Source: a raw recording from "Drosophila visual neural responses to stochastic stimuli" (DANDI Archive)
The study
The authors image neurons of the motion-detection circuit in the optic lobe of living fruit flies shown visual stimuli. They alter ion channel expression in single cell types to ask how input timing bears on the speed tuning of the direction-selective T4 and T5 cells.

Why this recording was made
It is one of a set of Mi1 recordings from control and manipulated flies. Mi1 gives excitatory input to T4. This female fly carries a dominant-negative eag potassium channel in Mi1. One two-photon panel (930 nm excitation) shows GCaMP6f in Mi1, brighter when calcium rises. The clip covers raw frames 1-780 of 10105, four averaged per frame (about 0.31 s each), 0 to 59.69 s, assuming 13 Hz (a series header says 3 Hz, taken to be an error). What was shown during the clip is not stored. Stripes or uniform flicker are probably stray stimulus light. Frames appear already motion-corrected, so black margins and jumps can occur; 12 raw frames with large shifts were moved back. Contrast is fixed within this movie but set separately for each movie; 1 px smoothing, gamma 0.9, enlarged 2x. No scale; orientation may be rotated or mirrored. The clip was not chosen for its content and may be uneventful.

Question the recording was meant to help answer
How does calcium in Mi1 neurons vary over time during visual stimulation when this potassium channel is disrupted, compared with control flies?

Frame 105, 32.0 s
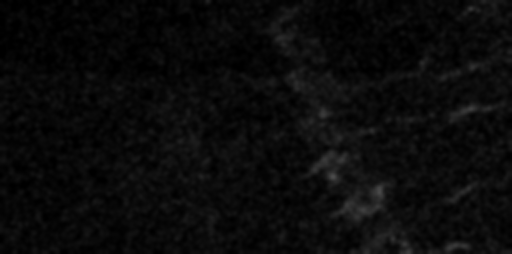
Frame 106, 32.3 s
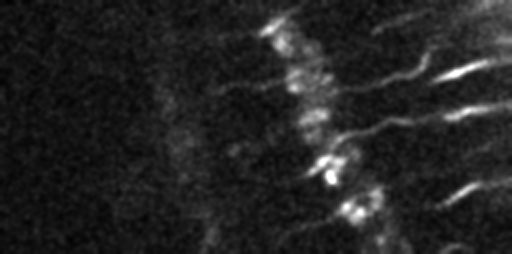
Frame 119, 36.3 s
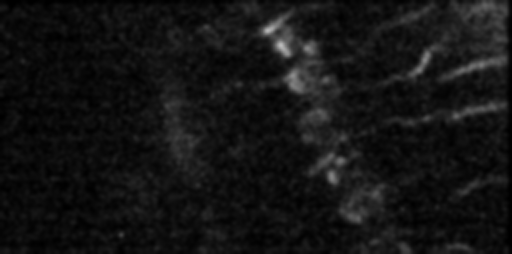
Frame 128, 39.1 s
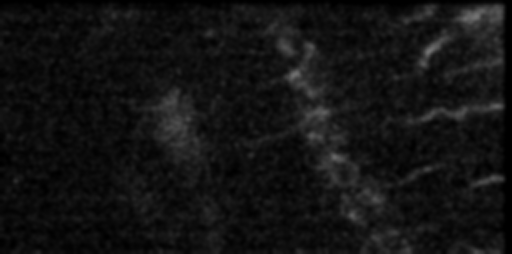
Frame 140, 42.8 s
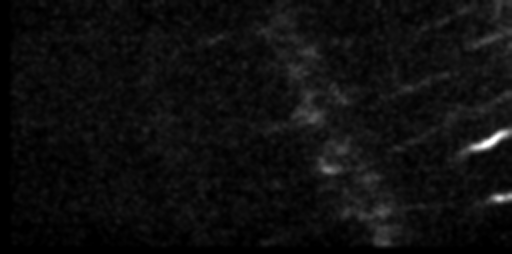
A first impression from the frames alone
Second arbor layer may hold calcium longer than the main arbor row. Seen: between 36.3 and 37.2 s, with many of the same neurites and arbors in view, the upper arbors dim while the second band becomes stronger. At 39.1 s the band is still conspicuous and the main arbors are dim. The band is also prominent at 16.9 and 28.9 s, late in the transients, but only a thin streak at 8.3 and 20.3 s, when the main arbors are near peak. Established: Mi1 arborizes in several medulla layers, and its deep arbor supplies T4. Inference: calcium in one layer may rise later or decay more slowly, through local channels, local inhibition or clearance. If the band is the M9-10 output layer, the calcium signal available to T4 could be slower than the signal in the brighter row. The notes put the 39.1 s case down to drift, but the change from 36.3 to 37.2 s is harder to dismiss that way. Differences in plane and out-of-focus light remain serious alternatives.

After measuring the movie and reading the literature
Faint layer's longer glow: probably drift and stimulus
In one episode a faint second layer of fly visual neurons stayed bright longer than the main layer, but the tissue was drifting and the stimulus was probably patchy, so these data cannot show that calcium truly lasts longer in that layer.

First, what could not be tested: whether the same Mi1 cells differ between layers in a fixed plane under a known stimulus. The stimulus is not stored and one plane was imaged. The tests that could stand in for it disagree, so the cause stays open.

Mi1 carries light-increment signals through the medulla, with arbors in several layers (established). In 1 of 1 such episode, a faint band outlasted the main arbor row: from 36.3 to 39.1 s the band/upper-row ratio rose from 0.36 to 1.04. The two stills the reader compared straddle a shared peak; afterwards the row fell faster.

Drift accompanies this. A plane index taken only from the right half of the image and the motion-correction margin both move through these frames, and across 76 bright frames band/row follows them (Spearman 0.64 and 0.57). The thin and broad forms of the band seen earlier belong to different planes.

Columns also differ. At frame 119 the top column was at 0.70 of its flash response, the bottom at 0.06. A corner on the other side of the row was just as sustained. In a similar plane, with lower columns active, the band was weak in 6 of 6 frames (168-173). A spatially patterned stimulus is inferred, not known.

Eight earlier flashes, apparently uniform because all columns respond, gave no difference unadjusted: residual 0.07 in the band, 0.10 in nearby columns, p=0.55; band higher one frame after peak in 4 of 8. But drift weakens that null. Adjusted for plane, band top is higher one frame after peak (log ratio +0.21, 0.02 to 0.39, seven flashes), whole band +0.14 (-0.01 to 0.35), and in 2 of 3 plane-stable flashes the ratio rises. Plane and neighbouring columns also underpredict band top in the episode. These count against my reading.

In four other movies, 13 of 13 well-correlated layer pairs show lag below one frame. Yet outer layers have higher lag-1 autocorrelation in 10 of 13, while skew is split 6 to 7.

Could processing have produced it? Yes: single-plane imaging, drift, motion correction and averaging four raw frames can create the apparent layer difference, and 0.31 s frames cannot resolve small delays. The clip is 780 of 10105 raw frames, hence one episode.

The band is probably the distal M1 arbor, judging by cell-body-like profiles beyond it, so the proposed effect on T4 probably does not follow. The source paper could not be opened. The nearest opened paper reports similar kinetics across layers in C2 and C3. I put a true layer difference at 15%; any role of eag is untested.

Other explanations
(1) Out-of-focus cell body or arbor of another column at the top of the band: about 35% as a contributor, not exclusive. FOR: broad blurred shape; a second round blob is slow after flash 94 (0.83, 0.66); somata lag their best-correlated row region by 0.06 s and 0.09 s in one movie. AGAINST: in other movies somata also show no lag (0.02, -0.01 s), and band top falls quickly after most flashes. (2) True slower calcium decay in the band layer: about 15%. FOR: plane-adjusted +0.21 at one frame, 2 of 3 plane-stable flashes, the unpredicted excess; in other movies the outer layer has the higher lag-1 autocorrelation in 10 of 13 pairs and lag-2 in 8 of 13. AGAINST: 13 of 13 pairs without lag, 7 of 13 skewed the other way, later flash residuals not different; autocorrelation also depends on region size and noise and on which columns were outlined. (3) Slower rise in the band: 0.47 against 0.66 of peak one frame earlier, p=0.11; with plane adjusted, no difference (+0.11, -0.34 to 0.79). About 5%. (4) Stray light or saturation: unlikely as the cause; local background removed and at most 0.08% of pixels clipped in the sampled frames 120 and 122.

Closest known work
Nearest opened: PMC13211874 (passages): C2 and C3, columnar neurons imaged in M1, M5, M8, M9 and cell bodies under full-field flashes; amplitudes differ by layer, kinetics reported similar. Same: layer-by-layer calcium in columnar medulla cells. Differs: not Mi1; its Mi1 data are from axon terminals. What would be new is only a layer difference within Mi1, which is not established here. PMC6079023 (opened): Mi1 calcium in layers 8-10, ex vivo, no between-layer timing. PMC5435463 (opened): Mi1/T4 anatomy, no dynamics. PMC7485980 (opened): serotonin in optic lobe, no Mi1 layer timing. PMC9884108 (abstract only): spatially restricted activity in antennal-lobe neurons. Layer-dependent calcium in fly visual neurons is recalled from memory; searches did not find it.

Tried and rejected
Whole-band against whole-row traces: mix planes and columns. Unadjusted flash comparison: a weak null, because the plane often moves during the decay; re-done with plane as covariate, which weakened the case for equal decay. The same decay measure does detect the 36 s episode (band 0.86, nearby columns 0.40), so the measure itself works. Flash 41 dropped from the adjusted test (a correction jump of about 35 px gives a negative residual). Plane index depends on structures that also change with stimulus, so margin was used beside it. Predicting the band from columns and plane left an excess. In other movies, 4 of 17 pairs fell below r=0.5 and some peaked at meaningless lags (1.23 s); not used. Regions there were placed by hand.

